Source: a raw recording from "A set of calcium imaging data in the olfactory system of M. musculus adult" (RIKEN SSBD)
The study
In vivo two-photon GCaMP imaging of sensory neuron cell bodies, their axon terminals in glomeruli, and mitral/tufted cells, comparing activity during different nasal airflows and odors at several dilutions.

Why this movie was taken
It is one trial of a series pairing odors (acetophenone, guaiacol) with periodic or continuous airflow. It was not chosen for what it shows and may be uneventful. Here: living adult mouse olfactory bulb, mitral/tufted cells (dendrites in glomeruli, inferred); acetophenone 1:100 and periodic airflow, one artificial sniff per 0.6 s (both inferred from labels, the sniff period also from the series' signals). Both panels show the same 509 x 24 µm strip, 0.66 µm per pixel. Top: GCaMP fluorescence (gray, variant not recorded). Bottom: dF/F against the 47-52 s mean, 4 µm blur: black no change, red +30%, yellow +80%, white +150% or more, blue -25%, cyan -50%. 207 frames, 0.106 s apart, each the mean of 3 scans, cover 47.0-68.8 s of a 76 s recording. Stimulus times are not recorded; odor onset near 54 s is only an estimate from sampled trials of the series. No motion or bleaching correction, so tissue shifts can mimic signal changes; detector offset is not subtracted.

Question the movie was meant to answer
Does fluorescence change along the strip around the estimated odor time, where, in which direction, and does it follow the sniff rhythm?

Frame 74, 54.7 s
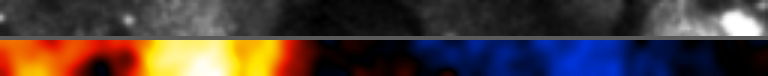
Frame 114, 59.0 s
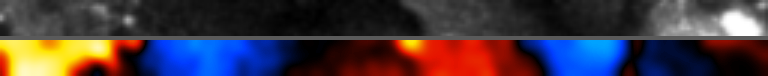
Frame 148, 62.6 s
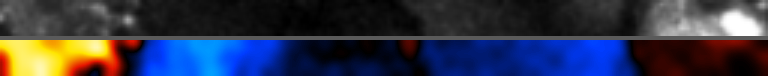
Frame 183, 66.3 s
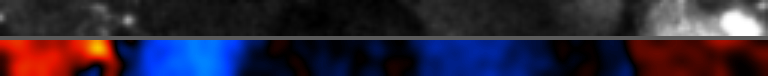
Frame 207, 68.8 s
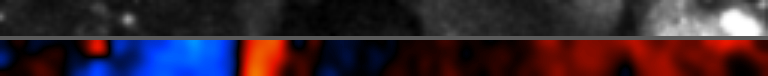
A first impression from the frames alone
Sniff-locked odor bursts skip one beat near 60.8 s and return at a different sniff phase with no loss of strength. Seen: the kymograph shows bursts about every 0.6 s until about 60.2 s. A gap of nearly 1 s follows, with a dip slightly below baseline, and then equally strong bursts on a shifted grid that holds to the end. Earlier notes measured a change from leading the dendrites nearest the bright body by about 0.2 s to trailing them by about 0.25 s. Those dendrites kept time, and the repeat trial showed the same shift. Established: weaker odor usually gives later responses, but also weaker ones. Here the timing jumps while amplitude stays near or above 130%, so dilution alone fits poorly. Inference: after valve closure, residual odor may reach the epithelium in the opposite airflow phase, for example by backflow. Alternatively, loss of odor-driven inhibition may reveal a later response window.

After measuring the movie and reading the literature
After an odor stops, bursts switch sniff phase
In one patch of smell-relay cells in a mouse brain, strong bursts continued at the sniffing pace after a pulsed odor stopped but shifted by about two-thirds of a cycle, while neighboring cells kept time; this happened in 2 of 2 acetophenone trials and 0 of 2 weaker guaiacol trials, and its cause is untested.

What cannot be tested comes first: odor concentration, valve state, airflow direction and sensory input were not recorded, acetophenone under continuous airflow was not available, and odor identity is confounded with dilution. The phase step is measured; its cause is inferred.

A mouse nose receives rhythmic airflow at 0.599 s per cycle. When acetophenone arrives near 54.7 s, dendrites left of the bright punctum burst to about +200% once per cycle. The first reader saw them miss a beat near 60.8 s and return off-beat. That is correct in 2 of 2 acetophenone trials. Peaks at 60.26 and 61.26 s are 1.0 s apart against 0.58-0.62 s elsewhere, and the new beat holds to the end of the excerpt. Relative to airflow-following dendrites, the bursts move from -0.18 to +0.25 s, in 408 of 408 image bins per trial. The same pixels carry both kinds of burst and drift is negligible. Averaging three scans cannot create it: simulated unshifted trains give raw intervals of 0.53-0.64 s only. The excerpt ends at 68.8 of 76 s, so the return to normal is unseen. Strength falls 10-15%, then halves; the dip below baseline does not repeat.

Neither guaiacol trial with periodic airflow shows the step (0 of 2; 0 of 408 bins each): bursts fade over about 3 s on the old beat. Guaiacol was ten times more dilute. The reference territories are not perfect, moving up to 0.03-0.06 s in acetophenone and 0.06-0.08 s in guaiacol trials, still far below 0.42 s.

In 2 of 2 continuous-airflow guaiacol trials exactly ten bursts appear, with almost no rhythm in L before or after. The odor is evidently pulsed and stops near 60.7 s. Assuming acetophenone followed the same schedule, later bursts are paced by airflow alone. They sit near antiphase to the airflow-following dendrites, so lingering acetophenone acting when clean air is not rinsing it off, or flowing back, is my leading account (0.4).

Evidence against that account is real. Territory B trails the left territory by 0.06-0.12 s before odor and in guaiacol, but leads it by 0.125-0.154 s after acetophenone (2 of 2). A rigid shift in odor arrival cannot do this, so receptor affinity or bulb inhibition must contribute. A leaking valve remains possible. Simple dilution fits poorly.

The nearest paper opened, PMC6597857, proposes that clean inhalation transiently removes odor components inside the nose. What remains unreported in the passages I read is the one-cycle step at odor offset. The probable source paper could not be opened, so novelty is provisional and rests on one territory in one field.

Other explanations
(a) Bulb circuit: offset removes odor-driven inhibition and a later window opens, or airflow-locked inhibition carves tonic excitation into late bursts. For: territories take different late phases, B and L reverse order (2 of 2), L troughs coincide with D's peak. Against: L was strongly excited, not suppressed, during odor; 0 of 2 guaiacol trials show it. Untested (no interneuron or input imaging). About 0.27.
(b) Delivery artefact: a complementary valve state carries residual acetophenone between inhalation pulses. For: immediate, reproducible, odor- or dose-specific step. Against: B/L order reversal. Untested (no valve or PID record). About 0.2.
(c) Falling concentration alone delaying the response. For: half-rise creeps 0.04-0.05 s later over about 3 s. Against: 0.42 s step at 10-15% loss of strength; in guaiacol L falls about 4-fold while moving under about 0.05 s. About 0.13.
(d) Airflow train jumps: excluded for acetophenone trials, D moves 0.03 s or less and E 0.06 s or less.
(e) Motion, focus, different dendrites: not supported, drift 0.1-0.2 µm, map correlation 0.94-0.96.
(f) Return to L's pre-odor airflow phase: excluded, pre-odor L-D is -0.09 s, not +0.25 s.
(g) Sampling or averaging: a simulated unshifted train averaged over 3 scans gives raw intervals of only 0.53-0.64 s (920 intervals), never 1.0 s.

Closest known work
Nearest opened: PMC6597857 (opened in part). Same: artificial inhalation with mitral/tufted and sensory-input imaging; clean-air inhalation can suppress activity, with the proposal that odor components inside the nose are transiently removed by each inhalation. Different: single inhalations at 0.25 Hz, endogenous odor. Left as new: an applied odor, and a one-cycle phase step at its offset in dendrites that stay active.
PMC13066794 (opened in part): post-odor OFF activity in mitral/tufted dendrites, acetophenone included, anticorrelated with ON activity; no sniff-phase analysis in passages read.
PMC3626767 (keyword): suggests retronasal signals could be recognized by exhalation timing. PMC4208450 (keyword): notes exhaled odor can contribute in free breathing but not with orthonasal-only vacuum, which counts against backflow if this rig lacked reverse flow.
PMC4672005 (keyword): latency and amplitude change with concentration and adaptation. PMC6397952 (keyword): cells signal concentration decrements, read from spike count. PMC3027679 (keyword): nasal flow rate reshapes responses. PMC9008203 (keyword): review of inhalation and exhalation odor channels. None showed an offset phase step in the passages read.
Iwata et al. 2017: not opened; from memory it reports odor-specific phase shifts during odor.

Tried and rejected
Airflow clock jump. Motion, frame duplication, display scaling. Spurious gap from 3-scan averaging (simulation). Different dendrites within L. Return to L's pre-odor phase. The below-baseline dip as real inhibition (not repeated). Generality over odors (0 of 2 guaiacol). A rigid common shift of all territories (B/L order reverses). 'No loss of strength' (10-15% lower, then halving). First fits at 0.615 s gave drifting phases and were replaced by 0.5993 s.

